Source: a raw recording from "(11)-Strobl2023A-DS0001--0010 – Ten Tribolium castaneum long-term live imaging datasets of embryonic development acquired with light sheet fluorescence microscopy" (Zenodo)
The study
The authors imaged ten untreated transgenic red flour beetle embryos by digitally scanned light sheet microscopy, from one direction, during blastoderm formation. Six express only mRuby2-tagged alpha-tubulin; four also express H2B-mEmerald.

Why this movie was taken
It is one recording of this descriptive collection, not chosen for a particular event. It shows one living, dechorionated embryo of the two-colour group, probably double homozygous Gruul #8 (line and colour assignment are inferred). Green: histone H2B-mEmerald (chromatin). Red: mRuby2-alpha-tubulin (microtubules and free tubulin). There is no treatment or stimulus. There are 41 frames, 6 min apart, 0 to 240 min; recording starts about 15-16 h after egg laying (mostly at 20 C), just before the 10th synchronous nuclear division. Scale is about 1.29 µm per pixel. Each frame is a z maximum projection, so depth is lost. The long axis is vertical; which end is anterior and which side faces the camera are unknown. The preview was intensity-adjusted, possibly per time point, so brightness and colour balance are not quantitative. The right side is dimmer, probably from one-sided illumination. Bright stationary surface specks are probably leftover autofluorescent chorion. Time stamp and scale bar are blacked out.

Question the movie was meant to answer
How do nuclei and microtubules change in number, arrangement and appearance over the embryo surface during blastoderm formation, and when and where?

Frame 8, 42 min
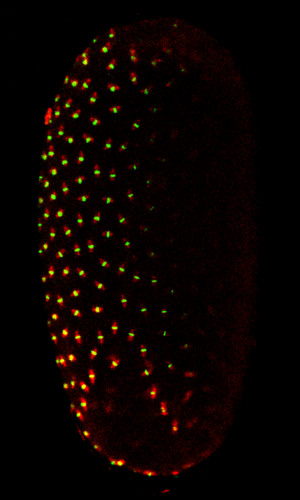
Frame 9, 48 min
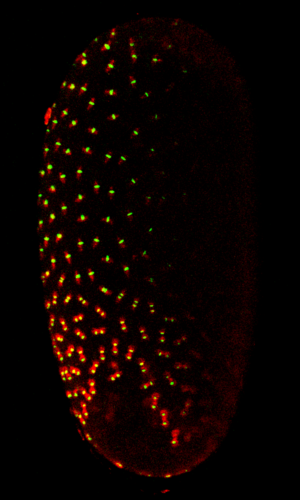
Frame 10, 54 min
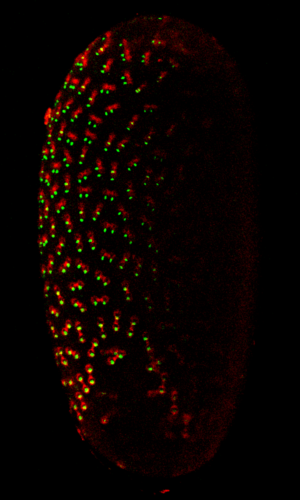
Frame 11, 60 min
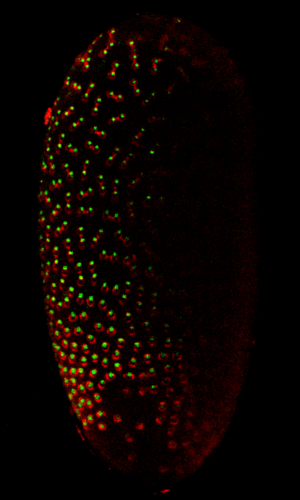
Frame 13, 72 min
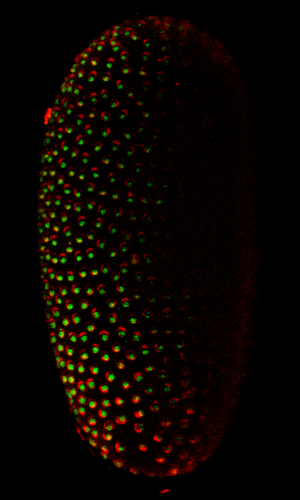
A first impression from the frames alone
Flow may set local nuclear density, and density may set where the next mitosis starts. In the frames: the lower region is sparse when it enters the second mitosis first. The upward recoils at 66-72 and 132-144 min then thin or decompress the lower half before it leads again. At about 192 min nuclei near the lower end look somewhat wider apart than at mid-embryo. Known: cycle length rises with local density in a cricket (PMC9259616), and in Drosophila the nuclear-to-cytoplasmic ratio slows late cycles. Inference: cortical flow after one mitosis could write the density pattern that times the next, a mechanical-to-cell-cycle feedback that the notes treat as two separate phenomena.

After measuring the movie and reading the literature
Local crowding did not predict division order
In this beetle embryo one end leads each division and is often slightly sparser, but in four embryos the first region to divide was the sparsest in only 6 of 12 divisions, and more crowded neighbours did not divide later.

First, what could not be tested: cause. Nothing was perturbed, and flow could not be tracked reliably just after mitosis. Only four embryos carry the nuclear marker.

The proposal has three links: post-mitotic flow thins the lower half of the egg, thin regions cycle faster, so flow decides where the next mitosis starts.

The description is partly right. In the main movie the lower end leads all three visible mitoses by pair timing. It is sparse before the first (6.8 against 11.8 nuclei per 10^4 um2, few nuclei). After the second, nuclei briefly crowd into the lower end (52.6 against 37.2) and relax to evenness (40.7 against 39.9). By 174-198 min it is about 15% sparser. Before the second mitosis it is not clearly sparser than the upper end.

The causal reading is not supported. Over four embryos the first third to divide was the sparsest in 6 of 12 mitoses, where chance gives about 4, and the densest in 4 or 5. DS0007 starts its third mitosis mid-embryo, in the densest third. Among individual nuclei at the same axial position, denser neighbourhoods did not divide later: the predicted sign appeared in 3 of 7 transitions with 6 neighbours and 1 of 7 with 12, with pooled slopes of -0.4 +/- 0.35 and -1.5 +/- 0.5 min per doubling. An injected 10 min effect was recovered stably in 6 of 7 (three embryos). Between generations, by contrast, density doubles while the cycle lengthens by 37-43 min.

Some results go the other way. In the second and third mitoses the earlier pole was the sparser pole in 7 of 8 cases, although two are near ties and the differences are often a few per cent; in the first it was 1 of 4. In DS0008 the last interval correlates with density by one timing method (rho 0.70) but not the other (-0.17). Count-based timing gives 9 min per doubling for the second mitosis; pair-based timing does not. So a coarse half-egg bias remains possible, about 20%. My preferred account, that each embryo carries its own wave order forward, is itself only moderately supported: order predicts the next mitosis in 5 of 8 pairs by pair timing and 3 of 8 by count timing.

One-sided projection and 6 min sampling limit this: lags are 3-11 min, and small polar deficits are close to model error.

The source passages read mention the waves but no density or flow analysis. The nearest opened paper finds local density lengthening cycles in a cricket. What remains is a bounded negative for this beetle.

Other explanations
1. Flow writes density, which times the next mitosis (first reader), about 5%. For: lower end sparse and leading in DS0008; brief compression and relaxation. Against: 6 of 12 match; null neighbour slope. The first link was tested only by proxy: density change beyond doubling against next anaphase time gives rho -0.92 to +0.60, positive (the predicted sign) in 9 of 16 comparisons. Flow itself was not reliably tracked.
2. A coarse half-egg density difference biases which pole leads, whatever made it, about 20%. For: 7 of 8 in M2-M3. Against: 1 of 4 in M1; in DS0010 and (pair timing) DS0009 the lead precedes the sparseness; in DS0009 M3 the lag shrinks (-5.6 to -3.0 min) where density predicts growth; M2 pole differences are only 0-9%. Not excluded.
3. Shared earlier cause or reverse order (arrival at the surface, regional cue, early division spreading nuclei), the mechanism I favour within the best account, about 45%. For: a leading pole present in M1 is retained in 3 of 4 embryos while relative density changes. Against: recordings start too late; no direct test; polarity unknown; mixed inheritance.
4. Projection, sampling or detection error creates part of the apparent density-timing link, about 30% as a contributor. For: 6 min sampling against 3-11 min lags; density-scaled matching gave mostly negative coefficients, but all-divided controls gave -0.55, -0.14 and -0.79. Against: M1 gap and wave are visible by eye.

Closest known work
Nearest: PMC9259616 (opened, passages). In a cricket, cycle length rises with local nuclear density within a time point (75-91% of nucleus pairs), flows are unimportant and divisions lose synchrony. Same: cycles lengthen as overall density rises. Differs: here no neighbour-scale dependence was detected and divisions stay a sharp wave. What is left as new is only this bounded negative in Tribolium, in 3-4 embryos.
PMC3813724 (opened, passages): Drosophila mitotic wavefronts from the poles with collective axial nuclear displacements, modelled as mechanical signalling. Same: wave plus displacement. Differs: mechanics propagates the same wave; it does not write density for the next.
PMC5374399 (opened, passages): density limits late interphase nuclear growth in Drosophila mutants; not division timing.
PMC3616919 (abstract only): Drosophila division waves start at the poles.
PMC10645513 (abstract only): cortex-driven flows spread Drosophila nuclei.
PMC10602009 (source, opened): no density analysis found.
Drosophila Cdk1-wave papers were seen only as references (PMC6027435), not read.

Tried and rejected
- Pair-snapshot logistic test: coefficient for density given position negative in 12 of 13 events, but rejected because sisters already far apart count as dense undivided nuclei.
- Previous-frame matching with a density-scaled radius: near-clean no-division controls (0-2 false), but all-divided controls carried similar negative bias; replaced by fixed-radius matching in a check. DS0007 38-39 and the late 31-34 and 33-35 controls were contaminated by earlier or incomplete division.
- Count-step anaphase times: secondary only, since counts enter both density and timing. DS0009 M1 lead is seen by pair timing only (count timing: 30.4/30.3/30.0 min).
- Nearest-neighbour flow tracking: aliased just after mitosis; density ratios used instead.
- DS0008 frames 1-5 green spots: mostly noise, not used.
- DS0007 left out of a check: its front is not linear along the axis.
- DS0007 M1 shows a strong opposite correlation (denser divides earlier, rho -0.74 to -0.77); not used as a main argument because early density is poorly sampled.

